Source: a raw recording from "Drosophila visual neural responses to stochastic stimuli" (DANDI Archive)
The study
The authors alter ion channel expression in single cell types of the fly motion-detection circuit and image neurons in the optic lobe of living flies during visual stimulation, to ask how the timing of excitatory and inhibitory inputs relates to the speed tuning of motion detection.

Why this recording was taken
It is one of many across genotypes, not chosen for what it shows, and may be uneventful. This female Drosophila melanogaster carries RNAi against the calcium channel cacophony in CT1, an amacrine cell that inhibits T4. The imaged cells are the direction-selective T4 (light edges) and T5 (dark edges) neurons, with GCaMP6f (brighter when calcium rises), by two-photon at 930 nm. Left: fluorescence, fixed contrast. Right: dF/F against each pixel's 25th percentile in the clip, -28.1% (black) to +332.5% (white). The clip covers 0 to 59.69 s in 195 frames, each averaging 4 raw frames (about 0.31 s), assuming 13 Hz; the series header says 3 Hz. It is the first 780 of 12762 raw frames. The session included isolated bars, but stimulus identity and times in this clip are not stored. Stripes or uniform flicker are probably stray stimulus light. Stored frames appear motion-corrected, so black margins and jumps can occur; 1 px smoothing; scale unknown; orientation may be rotated or mirrored.

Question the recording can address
Does T4/T5 fluorescence change during this minute, and if so where and when, as distinct from noise, movement or stray light?

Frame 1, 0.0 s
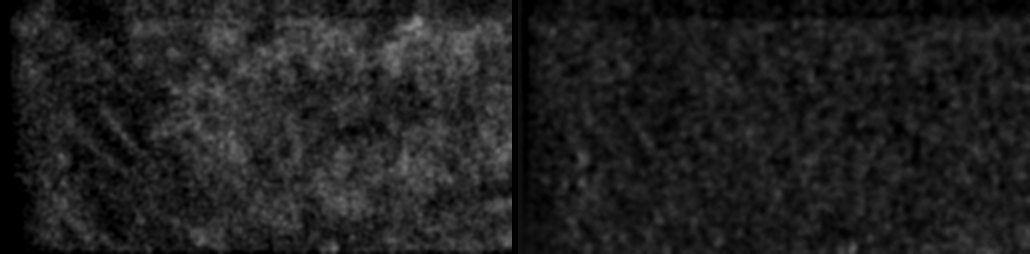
T4 and T5 neurons compute the direction of local motion. T4 dendrites in the medulla read light edges, T5 dendrites in the lobula read dark edges, and both send axons to the lobula plate, sorted into layers by preferred direction. From other work, T4 combines fast excitation from cells such as Mi1 and Tm3 with inhibition on the side its null direction comes from, some of it from CT1. CT1 is a single wide-field amacrine cell whose terminals act almost independently in each column, and it contacts T5 as well as T4 [PMC7069908]. Cacophony is the pore-forming subunit of the main presynaptic calcium channel, so its knockdown should weaken or reshape CT1's release. The experiment asks whether that alters responses, including speed tuning; one clip without a control cannot answer this.

At this moment the T4/T5 population appears to be near resting calcium. GCaMP6f gives a dim, patchy glow across a broad neuropil, probably packed axon terminals in the lobula plate, though the layers cannot be told apart. Fine oblique strands in the darker zone beside it are probably neurites. The dF/F is low and grainy, with no column or layer standing out. A small speck near the strands rises clear of the grain and is probably a neurite profile; calcium or focus could lift it.

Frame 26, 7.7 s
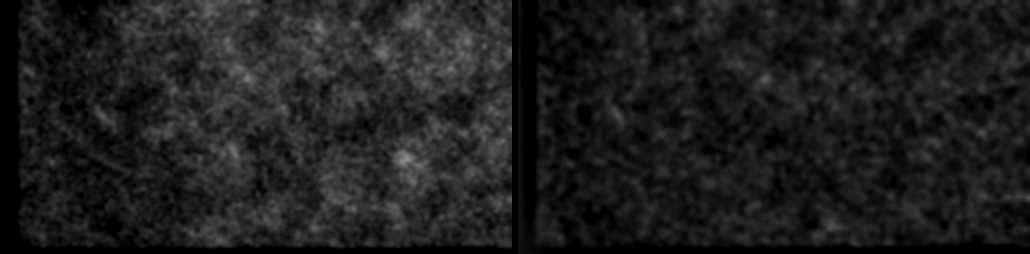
The T4/T5 population stays near resting calcium through these eight seconds. GCaMP6f dF/F remains low across the neuropil, with no column, patch or layer rising together as it would if a moving edge were driving cells of one preferred direction. A compact bright spot in the neuropil persists from about 1 s without a matching dF/F rise, so it is probably a terminal or varicosity with bright baseline fluorescence that is at rest for now.

The one clear change, building from about 6.8 s and marked at 7.7 s, is best read as brain movement: the margins widen, the neuropil loses its usual texture while staying registered sideways, and dF/F shows a bright streak beside a dark spot along an oblique neurite, as expected when a neurite leaves its usual place. The altered texture points mainly to a shift in depth.

The speck near the neurites comes and goes at one site, still clear at 3.4 s, so it is probably a small neurite profile. Its flicker could be calcium or focus. Quiet terminals cannot reveal whether CT1 inhibition is weakened.

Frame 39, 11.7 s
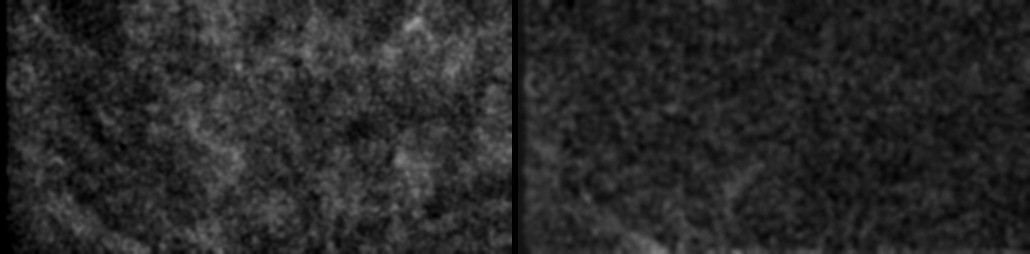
The brain settles back after its displacement, and then T4/T5 processes begin to take up calcium at the edge of the tissue. The streak along the oblique neurite, still there at 8.3 and 8.9 s, is gone by 9.8 s as the margins narrow and the neuropil regains its texture, which supports the earlier reading that movement caused it.

From about 9 s a slight glow lifts the whole field gradually, in neurite zone and neuropil alike. It has no structure of its own, so it is probably stray light from a visual display growing brighter, not calcium. No group of terminals stands out above it until 11.1 s.

At 11.7 s a curved band in the corner of the darker, neurite-bearing zone rises in both GCaMP6f fluorescence and dF/F, with a weaker oblique streak in the nearby neuropil. The confined, curved shape argues against stray light, and the rest of the neuropil keeps the texture it has in quiet frames, so calcium entering a group of T4/T5 processes that share input is likelier than a depth shift. A fall in the band while the surrounding anatomy holds still would strengthen that reading.

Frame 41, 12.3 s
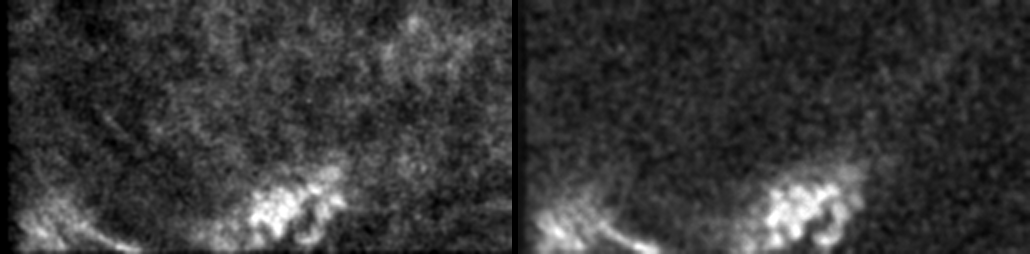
A group of T4/T5 neurons now takes up calcium strongly, the first convincing terminal activity in the clip. Within 0.6 s a cluster of knobbly profiles, probably axon terminals, climbs from baseline to near the top of the dF/F scale. Meanwhile the rest of the neuropil shows only an even, weak glow, and the compact bright spot and an oblique neurite are still recognisable. Neither a depth shift nor stray light would easily produce this, so the curved band that lit up at 11.7 s was probably the onset of the same response.

The active zone also spreads: a compact core at 12.0 s becomes a wider cluster by 12.3 s, extending deeper into the neuropil, while the patch on its other side dims. Because T4/T5 terminals are arranged retinotopically, this fits an edge or bar driving successive neighbours, though the stimulus is unknown. The curved neurite and tuft in the corner brighten together with the cluster and may belong to the same cells or to others sharing the stimulus.

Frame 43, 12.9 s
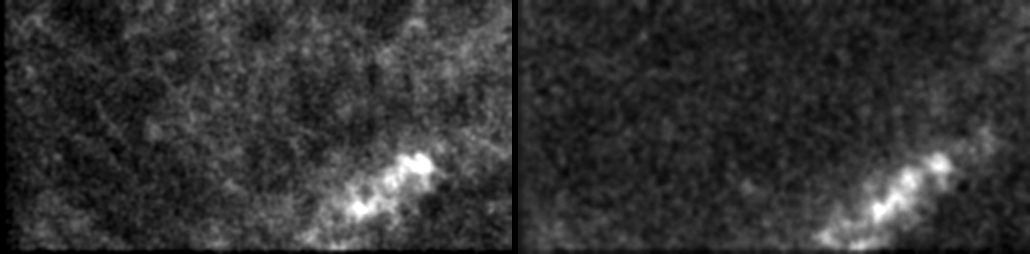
Calcium activity now travels through the T4/T5 population, so the "spread" I described is better read as a moving front. The knobbly cluster that was near the top of the dF/F scale at 12.3 s falls to a faint haze by 12.6 s. Neighbouring profiles farther along the same oblique strip light up instead, first a kinked process at the tissue edge with beads beyond it, then by 12.9 s a compact chain with weak dF/F ahead of it.

This order, rising ahead and falling behind, fits an edge or bar crossing the receptive fields of successive, retinotopically arranged cells. GCaMP6f is fast enough to show such brief responses, although a small depth shift may sharpen the changes. The strip could be one lobula plate layer, holding cells of one preferred direction, but that is a guess.

The corner tuft and curved neurite fade while a nearby oblique neurite stays in place, as I said would favour calcium over movement.

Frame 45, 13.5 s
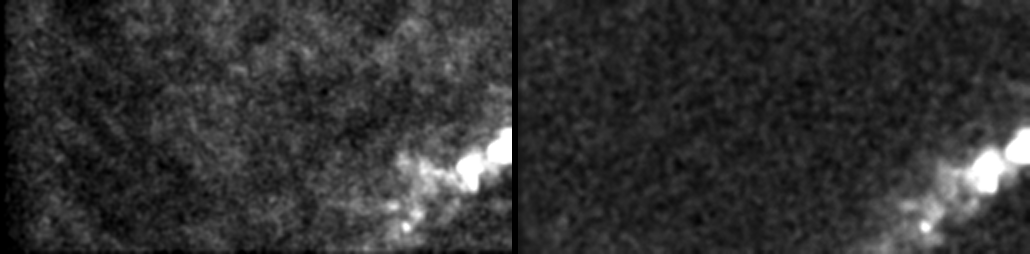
The travelling calcium front moves on along the same oblique strip and reaches the edge of the imaged field. At 13.2 s the T4/T5 processes in the chain brighten further, showing knobs joined by thin bridges as expected of varicose axon terminals, while profiles ahead that had only weak dF/F become distinct. By 13.5 s two swellings there exceed the top of the dF/F scale, which makes them look larger than they are. The chain behind fades to a haze, except for one small bright bead that may belong to a cell with a later or longer response.

This continued sequence strengthens the idea of an edge or bar crossing successive receptive fields. A drop this large within 0.3 s is quick for GCaMP6f, so slight movement in depth may contribute. Activity stays in the strip while the broader neuropil remains flat, which would fit a single lobula plate layer, though that is still a guess. Without the stimulus speed or a control, the timing says nothing about CT1.

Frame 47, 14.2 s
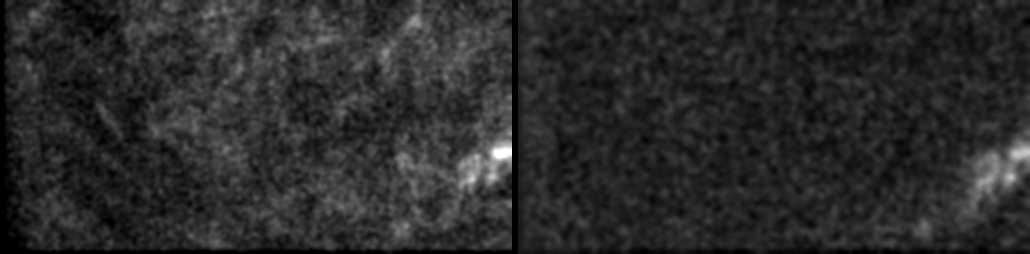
The T4/T5 response now dies down in the order in which it arose, as the calcium front leaves the imaged field. The chain is already a faint haze at 13.8 s, the swelling ahead of it falls next, and the process at the field edge holds longest, though by 14.2 s it too is well below the top of the dF/F scale. One bead between the last two brightens at 13.8 s while its neighbour declines, so cells were still being recruited locally.

As it dims, that swelling resolves into several separate knobs, correcting my description of it as a single swelling; it is probably a cluster of terminals from different cells. The lone bead behind fades over the same 0.6 s, outlasting its chain only briefly.

The fall probably reflects the end of calcium entry plus clearance, seen through GCaMP6f's decay. An oblique neurite also sharpens at 14.2 s, so a slight focus change may steepen it. The edge process still looks bright in raw fluorescence, but raw signal and dF/F fall together, so it is a response part-way through its decline.

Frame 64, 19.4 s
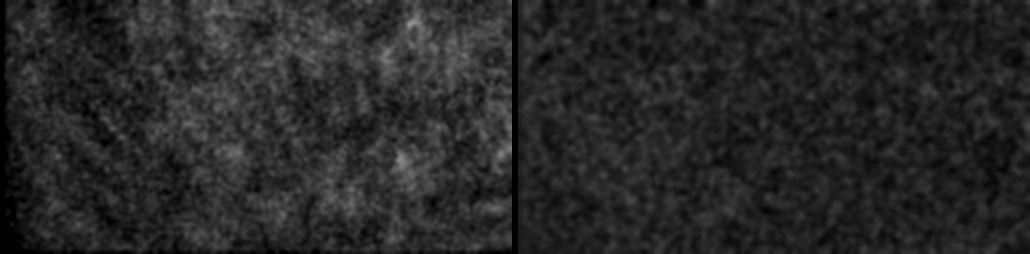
The T4/T5 terminals have returned to resting calcium and stay there, so this travelling response was brief. The knobs and edge process still active at 14.2 s have sunk into the dF/F background by 15.1 s, and nothing along the strip rises above noise through 19.4 s. Calcium was therefore cleared within about a second, with no visible lingering tail or second wave.

The whole field nevertheless stays slightly brighter than before the response, by the same amount in dim and bright tissue. That is what added stray light does, and not what calcium in particular cells would do. A display is therefore probably still lit, and steady light without a moving edge is not enough to drive these cells.

Most responding terminals hardly stand out at rest. The compact bright spot is an exception: it rose and fell with the passing front between 12.6 and 13.8 s and is now back at its bright baseline, so it is probably a responsive terminal.

At 16.0 s a curved neurite in the darker zone sharpens with faint dF/F, then fades by 16.6 s. With no terminals joining it, a small depth shift is likelier than calcium, though neither is excluded.

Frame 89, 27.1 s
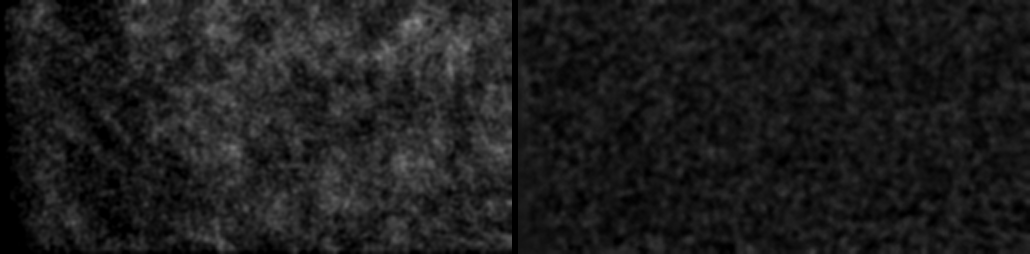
The T4/T5 neurons rest until about 24.0 s, then carry a second calcium front, weaker than the first but travelling the same way. At 24.3 s patches of terminals near the neurite-bearing zone rise together in GCaMP6f fluorescence and modestly in dF/F. By 24.9 s these have faded and a beaded cluster farther along is active, by 25.2-25.5 s a thin oblique chain reaches the field edge, and a curved process and haze beside it are the last to fade, by about 26.5 s. Rising ahead and falling behind again fits successive retinotopic cells.

The farther part of the route matches the strip used by the first front, including the compact bright terminal, which rises only modestly this time. The peak is about a third as high, and the curved band and oblique neurites stay silent. The neuropil keeps its quiet texture through most of the response, so calcium is likelier than movement.

Before and around this front, from about 21 to 26 s, the even stray glow that had lasted since the first response fades away. One possibility is that a bright edge drove the first front and a dark edge, moving the same way, drives this one, which would favour T4 first and T5 second. That is a guess, because the stimulus is not recorded.

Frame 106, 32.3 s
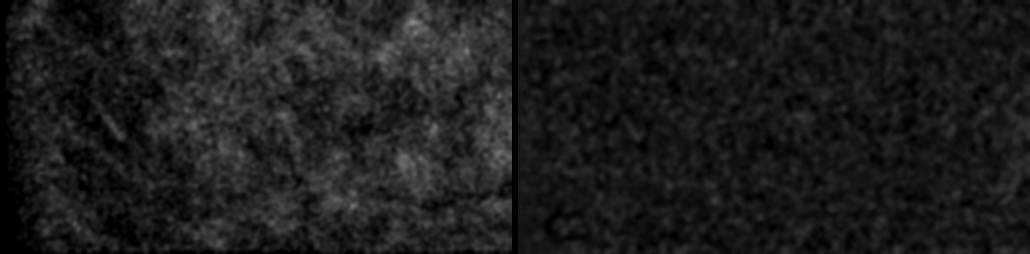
The T4/T5 neurons stay at resting calcium for these five seconds. GCaMP6f dF/F is flat across the neuropil, including the patches and the field-edge process that took part in the second response, so that response left no visible tail and no rebound. The cells are probably between stimuli, or seeing something that does not drive them.

Only single thin neurites change. In the darker zone a short process shows faint dF/F at 28.9 s, with a small spot close by at 29.5 and 31.4 s, and a different oblique neurite sharpens in raw fluorescence at 32.3 s with almost no dF/F. A short streak also appears in the neuropil near that zone at 30.5 s. These come and go separately, without terminals joining in and while the texture around them shifts, so slight changes in depth are likelier than calcium, although weak activity in one cell cannot be excluded.

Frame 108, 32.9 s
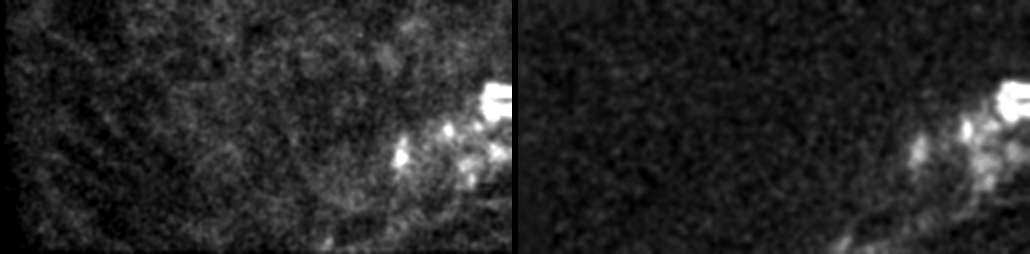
A group of T4/T5 neurons takes up calcium again, in a third response that starts abruptly at the field edge farthest from the neurite-bearing zone. Between 32.3 and 32.6 s, paired profiles there and a knobbly cluster beside them, probably axon terminals, climb from baseline. By 32.9 s the pair exceeds the top of the dF/F scale, so the terminals merge into one block, whose straight outline may partly come from motion correction at the border.

Recruitment also moves inward: two separate swellings brighten nearer the middle of the neuropil, along with thin processes at a neighbouring field edge, while the first cluster stays active. The innermost swelling is the compact bright spot, which also rose in the first two fronts, so it is a terminal that responds reliably. The second response travelled the other way, so this is probably a stimulus moving in the opposite direction. The oblique neurite fades at 32.6 s, but the remaining neuropil keeps its quiet texture and stays flat in dF/F, so calcium is much the likelier cause.

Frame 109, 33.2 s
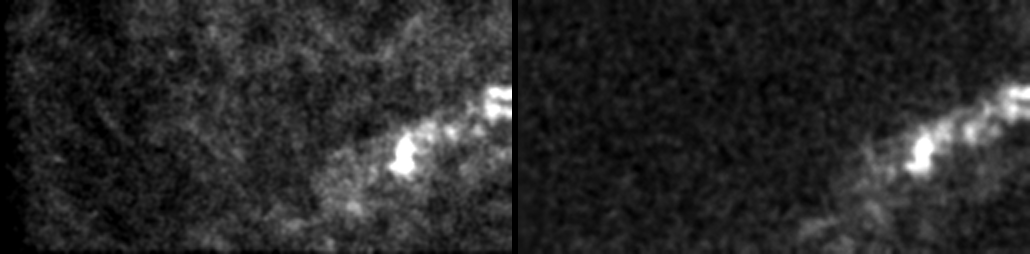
The third T4/T5 response is now a moving calcium front, advancing from the field edge toward the neurite-bearing zone. The paired terminals at the edge, saturated at 32.9 s, have dimmed enough to separate again into distinct profiles, while the inner swelling climbs past the top of the dF/F scale and gains a foot-like extension, probably a neighbouring terminal. A beaded strip of moderately active profiles links the two, and a weak haze has appeared ahead of the swelling. Rising ahead and falling behind supports successive retinotopic recruitment, in the opposite direction to the first and second responses.

The knobbly cluster beside the strip and most of the thin processes below it fall almost to baseline within 0.3 s. Such an abrupt loss is quick for GCaMP6f, but the texture elsewhere in the neuropil is unchanged, so a depth shift is not needed to explain it.

This beaded strip runs roughly parallel to the one used by the first two fronts and lies beside it, offset by about its own width, far more than the tissue has drifted. Neighbouring strips that carry opposite directions are what adjacent lobula plate layers would look like, although no layer marker confirms it.

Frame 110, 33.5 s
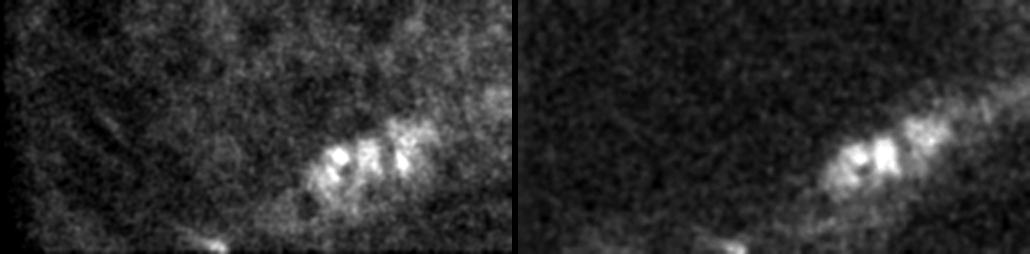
The calcium front keeps advancing through the T4/T5 terminals toward the neurite-bearing zone, again rising ahead and falling behind. The paired terminals at the field edge have sunk to a haze, and the swelling that was above the top of the dF/F scale has dropped to a moderate, granular cluster. Just ahead of it, where there was only weak dF/F at 33.2 s, a compact block and a broken ring of knobs are now strongly active. That haze was therefore probably the start of their recruitment. The small dark gap within the ring may be a process that is unlabelled or did not respond.

Farther along, beyond a stretch with only weak dF/F, an elongated process at the tissue edge brightens abruptly. It may belong to cells next in retinotopic order, or be a neurite of cells already active. An oblique neurite in the darker zone sharpens without a dF/F rise, so focus shifts slightly, but the ordered advance still favours calcium.

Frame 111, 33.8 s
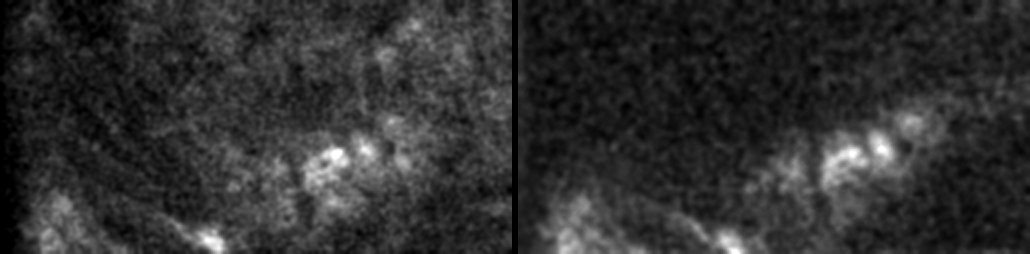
The calcium front keeps moving through the T4/T5 terminals toward the neurite-bearing zone, and cells at both ends of the row now show it. The rearmost cluster falls to a weak patch and the compact block narrows, while the ring of knobs only partly dims. Ahead of them, a haze of small profiles rises to modest dF/F in the stretch that was nearly quiet at 33.5 s. The active knobs are slightly displaced, so some of the change in their outlines is probably movement.

The process at the tissue edge brightens and now continues as a thin neurite running into the darker zone, and the corner tuft lights up with it. The tuft was active early in the first response, before that front travelled away; here it joins late as the front approaches. This reversed order suggests that the tuft and the near end of the strip share a region of visual space, and probably reflects a stimulus moving the opposite way. Whether the tuft belongs to the same cells is unresolved.

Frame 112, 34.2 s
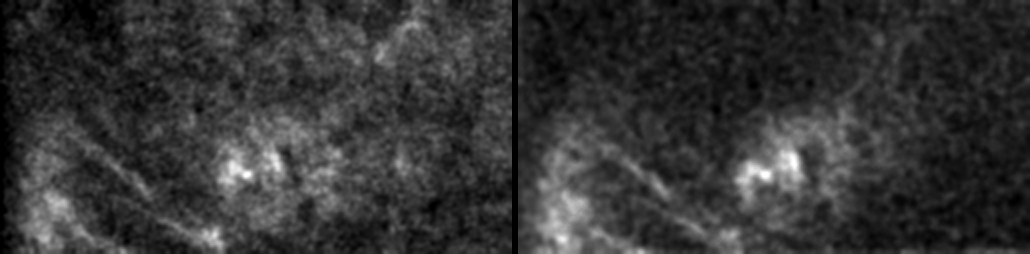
The calcium front advances another step through the T4/T5 terminals toward the neurite-bearing zone. The profiles that were only a haze at 33.8 s are now a strongly active pair of knobbly clusters, while the ring behind them falls to a diffuse glow and the rearmost terminals are nearly at baseline. The process at the tissue edge stays in place, so these are newly recruited terminals, not the old ring displaced. This again fits successive retinotopic cells entering and leaving their response.

The corner tuft strengthens and extends along the curved band seen in the first response, even as the edge process dims. Two oblique neurites beside it also stand out, this time with a clear dF/F rise. Such neurites have sharpened before through apparent focus shifts, but then with little or no dF/F, and the neuropil beside them now keeps its quiet texture. Calcium rising in fibres of the responding cells is therefore the likelier reading, although a small local shift cannot be excluded.

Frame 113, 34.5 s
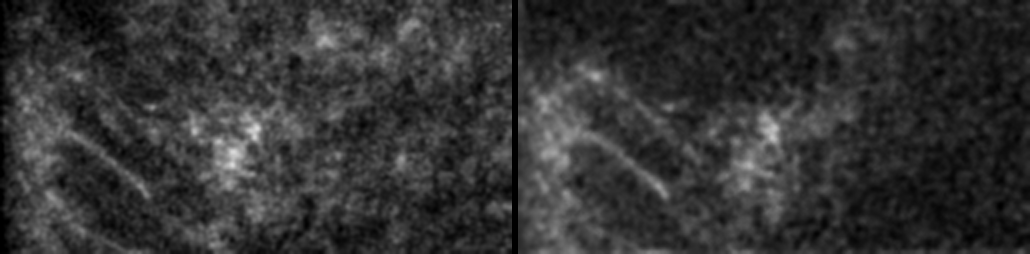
The third T4/T5 front reaches the border of the neurite-bearing zone and weakens there. Of the two knobbly clusters near the top of the dF/F scale at 34.2 s, the one farther from that zone has largely faded, and a granular, less active group is centred slightly nearer it. The process at the tissue edge fades almost to background. Only faint specks appear beyond, so the front is probably running out of responsive terminals in this plane.

Activity also travels within the curved band: the corner tuft dims while the band's far end brightens, as if the stimulus were passing along it too. One oblique neurite remains bright in dF/F, now joined visibly to the band, and a parallel one appears beside it. This favours calcium in fibres of the responding cells, which may link band and terminals. The neuropil's texture differs only slightly from quiet frames, so movement in depth is at most a minor contribution, though the sudden appearance of the second neurite leaves it possible.

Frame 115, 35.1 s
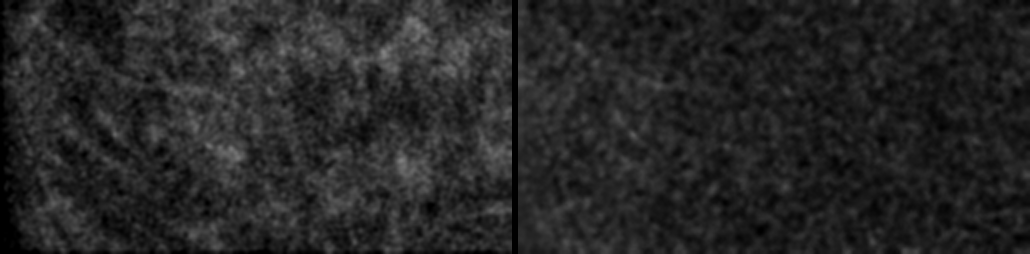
The third T4/T5 response ends here, so the front was running out. The granular terminals at the border, still moderately active at 34.5 s, are almost at baseline by 34.8 s, and no terminals nearer the neurite-bearing zone take over. The curved band falls with them but keeps a haze longer: at 35.1 s dF/F is flat across the neuropil apart from an even glow, while a faint haze and two short streaks remain over the neurite-bearing zone. The whole sweep therefore lasted about 2.5 s, probably until the stimulus left the receptive fields sampled in this plane.

The loss within 0.3 s is again quick for GCaMP6f. The oblique neurite breaks into fainter parallel lines while a thin wavy process briefly appears near the border with the neuropil, so a small movement in depth may hasten the fall. The compact bright spot stays recognisable, however, and terminals stay dim at 35.1 s, which supports a real return toward resting calcium. A weak patch remaining at the cluster site without a dF/F rise is probably baseline fluorescence.

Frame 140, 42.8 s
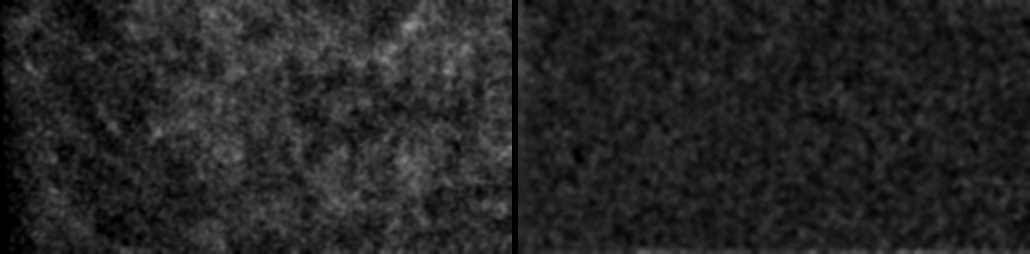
The T4/T5 neurons rest at baseline calcium for most of these eight seconds, with no fourth response apparent. The faint dF/F haze and short streaks left over the darker, neurite-bearing zone at 35.1 s are gone by 36.3 s. They may be the last of the calcium signal in the fibres and curved band, which were active late in the third response, although a small depth shift in this dim zone could look similar.

After that, no structure rises above noise in the neuropil. As after the first response, an even glow lifts dim and bright tissue by a similar amount through 42.8 s, as stray light from a lit display would. Oblique neurites appear and fade in raw fluorescence without a dF/F rise, as expected of slight focus changes, and the compact bright terminal stays at its baseline.

The terminals that responded show no visible rebound or spontaneous activity, even though the display is probably still bright, which suggests that they need a moving or changing stimulus to bring in calcium. This quiet period does not show whether CT1's inhibition is weakened.

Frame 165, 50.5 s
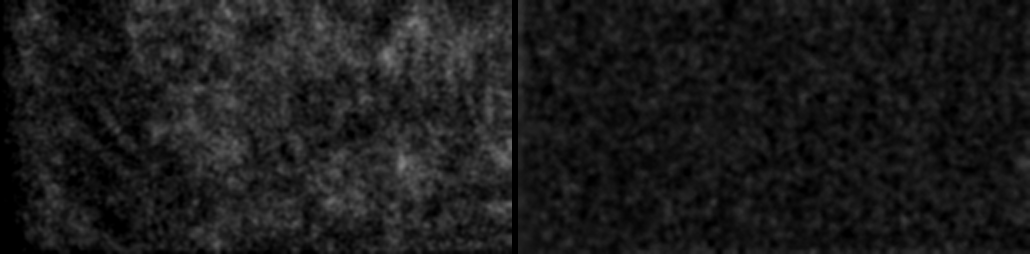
The T4/T5 neurons carry a fourth calcium front, weak like the second but travelling the same way as the third. At 44.6 s a small profile near the field edge farthest from the neurite-bearing zone brightens in GCaMP6f fluorescence and dF/F, and by 44.9 s neighbouring profiles along that edge join it. At 45.2 s the compact bright terminal and its short tail rise about 2.4-fold over baseline, and at 45.5 s beads beside it follow. From 45.8 s activity survives only as a weak haze, which moves on toward the neurite-bearing zone, reaches its border at about 47.1 s and is gone by 47.7 s.

The haze is close to noise in single frames, but its steady displacement over six frames makes a front the best reading. It takes about two seconds to cross, and the neuropil keeps its quiet texture, so movement is unlikely. The curved band shows at most a trace.

The even stray glow present since the third response fades between about 46 and 49 s. As with the first pair, a strong front came with rising light and a weak one, in the same direction, with falling light. A bright edge followed by a dark edge would explain this, but the stimulus is not stored.

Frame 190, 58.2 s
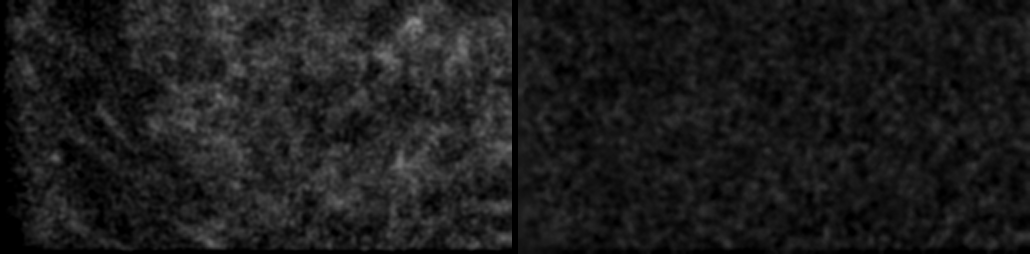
The T4/T5 neurons stay at resting calcium through these eight seconds. GCaMP6f dF/F is at noise level across the neuropil, including the strips that carried the travelling fronts. The faint rise at the field edge at 50.5 s recruits no neighbouring terminals, so it was probably noise or border movement, not the start of a fifth response.

Oblique neurites sharpen and fade, and a small speck stands out beside them at 58.2 s, without a matching dF/F rise, as expected of slight focus changes. The compact bright terminal, which took part in all four fronts, also persists without a rise, so its brightness now is baseline fluorescence.

The even stray glow is at its lowest of the clip, so the display is probably dark or dim. This flat baseline supports the earlier responses as discrete, probably stimulus-driven events, not ongoing spontaneous activity. Silence like this says nothing about CT1's inhibition.

